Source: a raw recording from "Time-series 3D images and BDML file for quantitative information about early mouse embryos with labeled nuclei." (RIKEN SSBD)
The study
Fifteen ICR mouse embryos with fluorescent histone H2B were imaged in 3D every 10 min for about 3.5 days from the pronuclear stage, to develop a method for segmenting nuclei. Eleven carry H2B-mRFP1; four, imaged under different conditions, carry H2B-mCherry.

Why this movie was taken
It is one of the H2B-mRFP1 recordings, not chosen for any particular event. It shows one living preimplantation embryo in culture, with no treatment or stimulus recorded. Grey is H2B-mRFP1, marking chromatin (nuclei, mitotic chromosomes and polar-body chromatin); cell outlines are unlabelled. There are 11 frames, 8 h 20 min apart, from 0 h to 83 h 20 min after imaging began (times inferred from file numbers; time since fertilisation unknown). Only every 50th time point is present, so whole divisions can fall between frames and single nuclei cannot be reliably followed. Each frame is a maximum projection of 51 confocal planes 1.75 µm apart, so nuclei at different depths can overlap. Field 98 x 102 µm, 0.2 µm per pixel after 4x enlargement. Contrast is fixed (gamma 0.55, brightest spots clipped), with light smoothing and no bleaching or drift correction.

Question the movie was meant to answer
How do the number, size, brightness and arrangement of labelled nuclei compare from frame to frame, and how separable are they for segmentation?

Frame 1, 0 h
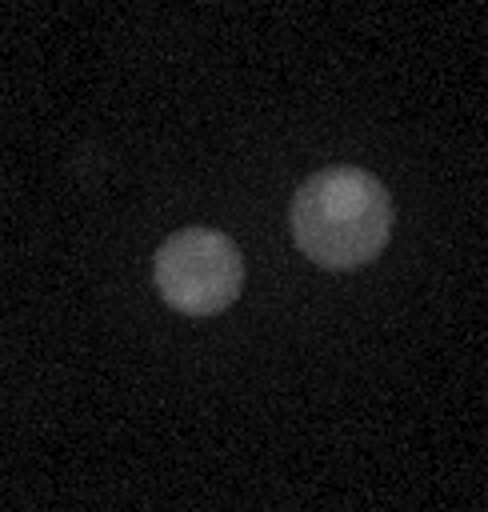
A mouse embryo before implantation divides inside the zona pellucida without growing overall, so cleavage splits the egg's cytoplasm among ever smaller cells. Normally the one-cell zygote holds two haploid pronuclei, one from the sperm and one from the egg. They swell, replicate their DNA and move together, and their chromosomes first share a spindle at the first mitosis. Transcription from the embryo's genome rises strongly at the two-cell stage, and compaction and blastocyst formation follow over about three days. H2B-mRFP1 joins nucleosomes and so reports chromatin, letting the recording test how nuclear number, size and spacing change as cells multiply and nuclei become harder to separate.

Here the embryo has two round, interphase nuclei, about 21 and 18 µm across and roughly 11 µm apart in projection. Given the stated starting stage, they are most likely pronuclei that have swollen but not yet met. The larger is probably paternal, as is typical in mouse, but H2B cannot show parental origin; without cell outlines, an early two-cell embryo is not strictly excluded. A brighter 9 µm patch lies within the larger nucleus. The larger pronucleus of three sibling embryos carries the same patch, too regular for a polar body at another depth, so it is probably internal: perhaps histone held in or around the large nucleolus precursor body that forms in zygotes (PMC6101414). A far dimmer body, about 10 µm across and away from both nuclei, is the likelier polar body. Both nuclei carry modest, fairly diffuse label, with no condensed chromosomes, so neither is in mitosis.

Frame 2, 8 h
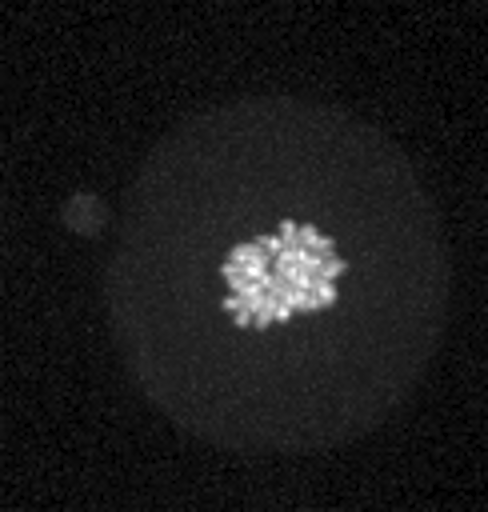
The embryo is in its first mitosis, before anaphase. The two pronuclei have given way to one central cluster of condensed chromosomes, about 25 by 22 µm, with short arms projecting all round. Their envelopes have presumably broken down, letting spindle microtubules gather both parental sets. A cleft still partly divides the cluster in two, perhaps because the sets have not fully mixed; other work in mouse shows each genome first assembling its own spindle. This could be prometaphase or a metaphase plate seen face-on, since the spindle is unlabelled.

Compaction concentrates H2B-mRFP1 and brightens the chromatin, though newly made H2B probably adds to it. Faint label now fills a single round cell about 70 µm across, probably unbound H2B, some released from the pronuclei. This single cell settles the earlier doubt: the 0 h nuclei were pronuclei. A dim 9 µm body just outside it is probably a polar body.

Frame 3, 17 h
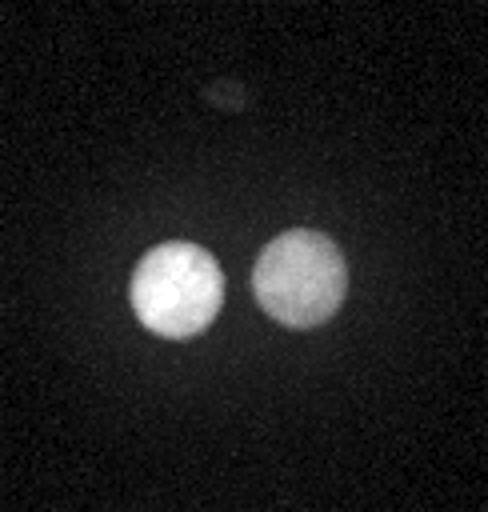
The embryo has completed its first chromosome segregation and is in interphase, most likely as a two-cell embryo. The mitotic chromosomes have been replaced by two smooth, round nuclei, each about 20 µm across, and each should now carry both parental genomes. Anaphase and cytokinesis fell between frames, and without cell outlines a binucleate single cell is not strictly excluded. The nuclear centres lie only about 25 µm apart in projection, close for blastomeres of this size, so the division axis is probably tilted in depth.

Chromatin has decondensed, yet one nucleus is about as bright as the condensed chromosomes were and the other is brighter still, suggesting that more H2B-mRFP1 has accumulated. The even cytoplasmic label with its sharp cell edge is gone, which fits rebuilt envelopes importing free histone; the halo that remains fades smoothly away from the nuclei and is probably their own blurred light. Depth-dependent signal loss could explain the unequal brightness of the two nuclei, as could unequal H2B content. The probable polar body stays dim but lies elsewhere, so it shifted or the embryo rotated. Both nuclei remain easily separable.

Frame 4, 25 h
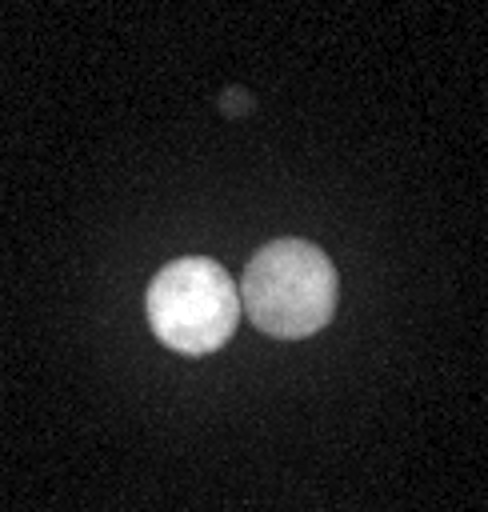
The embryo is still in the long second interphase, probably as two cells: both nuclei stay smooth, round and about 20 µm across, with no condensed chromosomes. A division in this interval would have raised the count, so this cycle has lasted at least 8 h and up to about 17 h. In other mouse embryos, two-cell DNA replication ends within several hours and a long G2 follows, overlapping the main rise in embryonic transcription. These nuclei are therefore probably in G2, though H2B-mRFP1 reports neither replication nor transcription.

The nuclear centres have moved from about 25 to 20 µm apart in projection, leaving the nuclei almost touching. Tilting of the embryo or nuclear movement within the cells could explain this; a binucleate cell remains possible. The same side stays brighter. The dimmer nucleus has not gained label, but the brighter one is partly clipped, so a gain there would not show. The probable polar body remains dim and nearly in place. The two nuclei are still distinguishable, but only a thin gap separates them.

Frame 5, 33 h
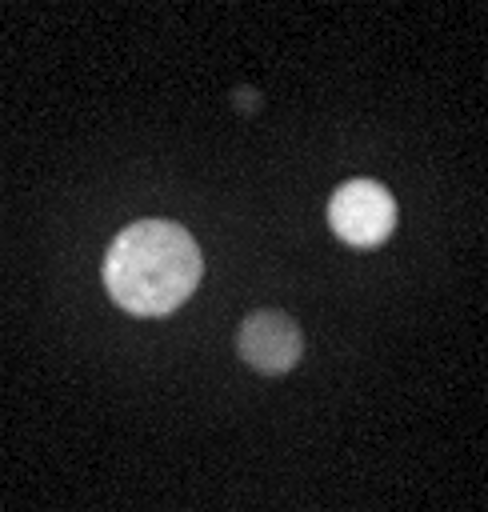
One blastomere has completed its second division before its sister, most likely leaving a three-cell embryo. Two smooth interphase nuclei about 14 µm across now accompany one 20 µm nucleus, which matches the earlier nuclei in size and probably belongs to the undivided cell. That cell has stayed in interphase for at least about 16 h; its mottled chromatin with a few bright foci fits late G2, but no chromosomes are condensed. Sister blastomeres of mouse embryos commonly divide out of step, often by an hour or more. Nuclei sharing one cytoplasm usually enter mitosis together, so this asynchrony argues against the binucleate cell considered earlier.

The small nuclei are probably sisters with similar chromatin content, yet one is much dimmer. Depth-dependent signal loss is the likeliest reason, making it a plausible explanation for the earlier brightness difference too. The probable polar body remains faint and nearly in place. All three nuclei are now widely spaced and easily separable, although the dim one would challenge a single intensity threshold.

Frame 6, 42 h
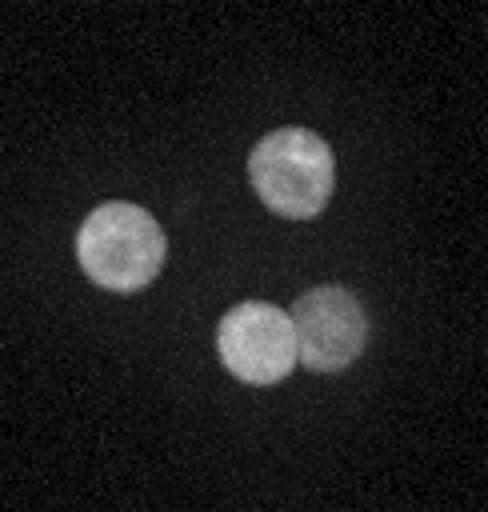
The second blastomere has now divided, completing the four-cell stage: the 20 µm nucleus is gone and the embryo has four interphase nuclei, each about 16 to 18 µm across. The mitosis itself fell between frames. If the earlier pair did not divide again, which the count of four supports, those nuclei grew from about 14 µm, roughly doubling in volume. Protein import and chromatin decondensation would drive such growth, and DNA replication has probably occurred. Spreading similar H2B through a larger volume would help explain why no nucleus matches the brightest at 33 h.

Darker patches within some nuclei are probably nucleolar regions poor in chromatin, while a bright bar in one is probably dense chromatin; none is in mitosis. Similar sizes now hide which cells divided first. Two nuclei overlap in projection at probably different depths, consistent with a compact, tetrahedron-like packing; depth could also explain the dimmer one. They would need 3D data to separate cleanly. The probable polar body is no longer distinct, either hidden by a brighter nucleus or faded.

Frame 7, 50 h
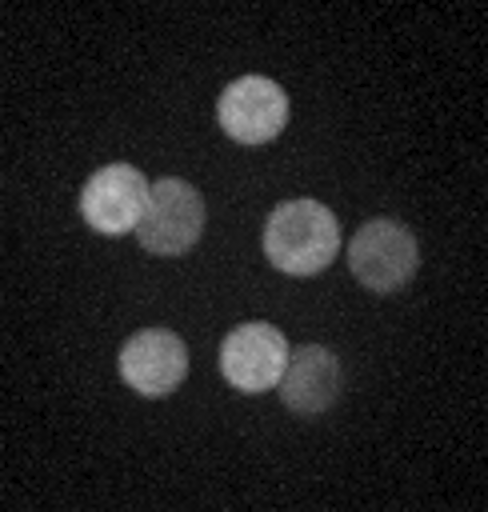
All four blastomeres have probably divided once, bringing the embryo to the eight-cell stage. Eight round interphase nuclei, about 14 to 16 µm across, replace four of 16 to 18 µm. Again the mitoses fell between frames. If each cell divided once, the daughters of the late two-cell blastomere completed a cycle in under about 17 h, whereas their mother took at least that long. This fits the shorter third cycle known in mouse.

Each nucleus is smaller, but total nuclear volume has probably risen somewhat. Because cleavage adds little cytoplasm, nuclei now take up a larger share of the embryo. One nucleus has a chromatin-poor patch, probably a nucleolus.

Three nuclei are dim yet similar in size to the rest, which favours depth over lower DNA content. Two of them overlap brighter nuclei, but such pairs need not be sisters. Compaction usually begins at this stage; nuclear labelling cannot show it. All eight can be counted, though overlaps and dimness would challenge 2D thresholding.

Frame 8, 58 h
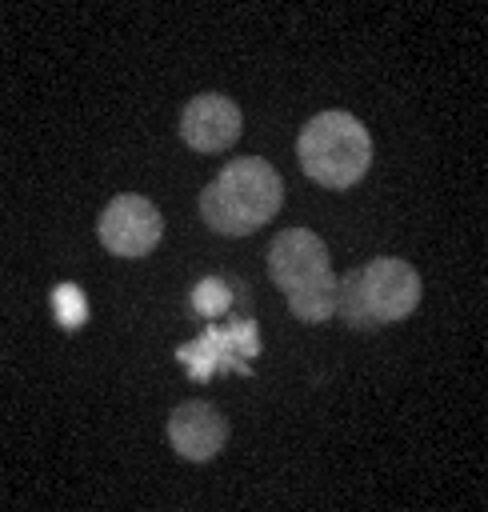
The embryo is passing from eight toward sixteen cells, and its blastomeres are dividing out of step. About ten interphase nuclei, mostly 12 to 13 µm across and one very faint, look like new daughters. One 15 to 16 µm nucleus matches the 50 h sizes and probably belongs to an undivided cell. Another cell is in mitosis before anaphase: its condensed chromosomes form a ragged cluster, about 17 by 12 µm, with arms projecting as in prometaphase.

Two compact, bright bodies about 8 to 10 µm long and 28 µm apart are probably sister chromatin sets just after segregation, not yet decondensed. Their differing brightness could reflect orientation or depth, and a polar body or dying cell remains possible. On this reading six of eight blastomeres have divided, giving 14 cells, though overlaps make the count tentative.

Interphase nuclei are generally dimmer, perhaps because reporter supply lags behind chromatin replication, or through bleaching. Touching nuclei and this wide brightness range now make separation harder.

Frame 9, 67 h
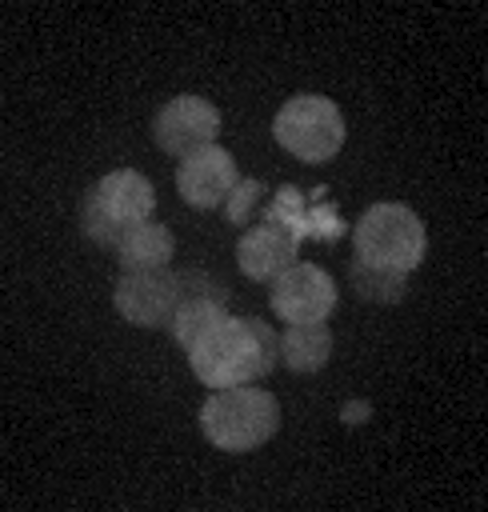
The embryo has reached about the sixteen-cell stage: some 16 to 18 interphase nuclei, mostly 10 to 15 µm across, surround one cell in mitosis. The prometaphase cluster of 58 h is gone, so that cell has probably divided. The two bright compact bodies have also disappeared, as expected if they were sister sets that decondensed; a dying cell's compact chromatin would more likely have persisted.

The mitotic cell is probably in prometaphase: its chromosomes form a ragged cluster about 16 by 12 µm, with a small piece apart that may be an unaligned chromosome. It could be the last eight-cell blastomere or the first to start the next round.

Even condensed chromatin is dimmer than at 58 h, which fits reporter dilution or bleaching, though depth may contribute. Two small bodies, one peripheral and one among the nuclei, could be polar-body chromatin, micronuclei or fragments. Cells at this stage normally begin separating into outer and inner populations, but nuclei alone cannot show this. Widespread overlap now makes the count and 2D segmentation unreliable.

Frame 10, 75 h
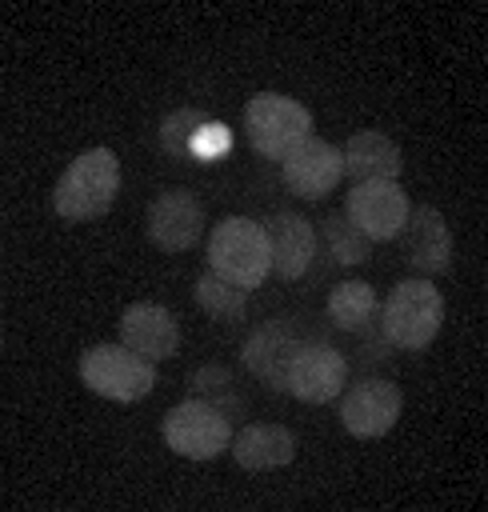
The embryo is moving from sixteen toward thirty-two cells, out of step: about 22 to 24 interphase nuclei, mostly 10 to 14 µm across, imply at least several divisions since 67 h. The ragged prometaphase cluster is gone, so that cell probably divided.

The nuclei now span roughly 80 by 76 µm, up from about 71 by 73 µm at 67 h, though only slightly more than at 58 h, and several outer ones are oval. Both could fit outer cells stretching into trophectoderm as fluid starts to accumulate in a blastocoel. The widest gap without nuclei is about 18 µm, which does not prove a cavity, and rotation or flattening of the embryo could also widen the projection.

One cell has a compact, smooth, two-lobed chromatin body about 8 µm across, far brighter than the mitotic chromosomes at 67 h or any chromatin in three sibling embryos at this time. Chromatin that condensed while the reporter was more plentiful could keep such brightness, so pyknosis in a dying cell is likely; a metaphase plate seen edge-on or closely spaced anaphase sets are less likely. The body resembles the peripheral bright one at 58 h in size and brightness, but none was visible at 67 h, so a link is only a guess. Other nuclei are dimmer still, fitting continued reporter dilution or bleaching. Spreading separates many nuclei, but the faint ones challenge detection.

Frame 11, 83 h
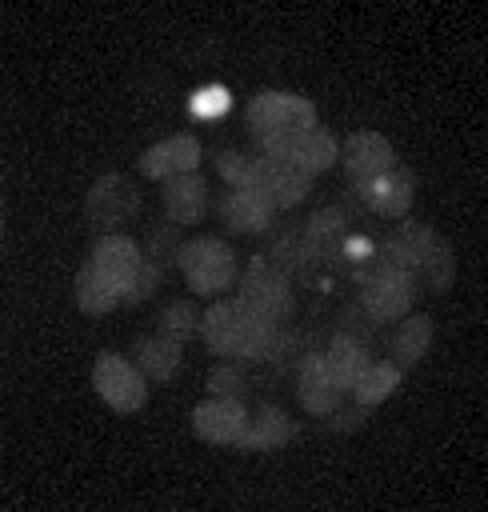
The embryo has reached about the thirty-two-cell stage: roughly 30 to 35 interphase nuclei, mostly about 9 to 12 µm across, imply further divisions between frames, and no cell is clearly in mitosis. The nuclei still span about 75 µm, so cleavage has packed more of them into a similar space. Some outer nuclei remain oval, as in stretched trophectoderm, but the widest nucleus-free gap has shrunk from about 18 to 8 µm. Blastocoel expansion is therefore unproven; a cavity hidden under other nuclei, or one that collapsed, remains possible. One sibling embryo already shows a clear cavity ringed by flattened nuclei at this time.

The two-lobed body has kept its shape and brightness for 8 h, far longer than metaphase or anaphase normally lasts, which makes the mitotic readings at 75 h very unlikely. It now lies outside the nuclei, fitting a dead cell's pyknotic chromatin, perhaps extruded. The probable polar body was more than ten times dimmer earlier, so this is unlikely to be it. Three smaller compact spots, about 2 to 4 µm, are probably apoptotic fragments, though micronuclei are possible; apoptosis is common in preimplantation embryos (PMC8085119). Fainter interphase nuclei fit further reporter dilution or bleaching, and crowding again makes separation difficult.

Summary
The embryo cleaves without overall growth, so each round of DNA replication and mitosis shares the egg's cytoplasm among more, smaller cells. Two separate pronuclei (0 h) gave way to one cluster of condensed chromosomes in the first mitosis (8 h), then to two interphase nuclei (17 h), which persisted at 25 h. The second division was staggered: one blastomere had divided by 33 h, the other by 42 h. Eight nuclei followed at 50 h, so the third cycle was probably shorter than the long two-cell stage. Divisions then stayed out of step, with mitotic cells beside interphase cells at 58 and 67 h. The embryo reached about sixteen cells at 67 h and about thirty-two at 83 h. Oval outer nuclei from 75 h fit trophectoderm stretching, but unlabelled cell outlines leave compaction unproven, and no cavity is evident at 83 h, when one sibling embryo already shows one. At least one cell probably died late. Every division is inferred from changed counts, since most mitoses fell between frames.

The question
The movie answers this partly. Number and size are clear early: two nuclei near 20 µm (17 and 25 h), four of 16 to 18 µm (42 h) and eight of about 13 to 16 µm (50 h). By 83 h there are roughly 30 to 35 of about 9 to 12 µm, only an estimate. Brightness rose from 0 h to 17 h, then interphase nuclei dimmed steadily from 42 h, to about a tenth of the 17 h level by 83 h; three sibling embryos show a similar rise and fall, although depth affects individual nuclei. Separability is good through 33 h; overlap begins at 42 h and makes 2D counting unreliable from about 67 h. Projections cannot test how separable the nuclei are in 3D, nor the segmentation method itself.

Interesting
1. The two-cell sisters divided out of step (33 h). The lag could reflect unequal genome activation, DNA repair or normal variation. Asynchrony is nearly certain, but its length is known only as under about 17 h. In ICR embryos a difference at this division did not separate those later born from those aborted, whereas asynchrony in the next two cycles did (PMC9174281). The full 10-min series would time the lag, and lineage tracing would test whether early and late daughters differ in fate.

2. From 17 to 83 h, total nuclear volume rose roughly two- to threefold by estimate from diameters, while cell number rose about sixteenfold. Chromatin should therefore be more concentrated, yet the interphase signal fell, suggesting less reporter per genome or bleaching. In comparable ICR work H2B reporter mRNA is injected into the zygote (PMC9174281); if so here, a finite supply running out would explain both the early rise and the later fall. I am moderately confident of dilution. Integrated 3D intensity, DNA staining and embryos imaged rarely would separate these.

3. A bright compact body lasted from 75 to 83 h, joined by smaller spots. Its lasting brightness, while every other nucleus dimmed, suggests chromatin that condensed and stopped exchanging histone earlier. Death after faulty chromosome segregation is possible, and the detached chromatin at 67 h is suggestive, but the link is a guess; so is any link with the similar body at 58 h. The full series, caspase and lamin labels, and single-cell karyotyping could test it.

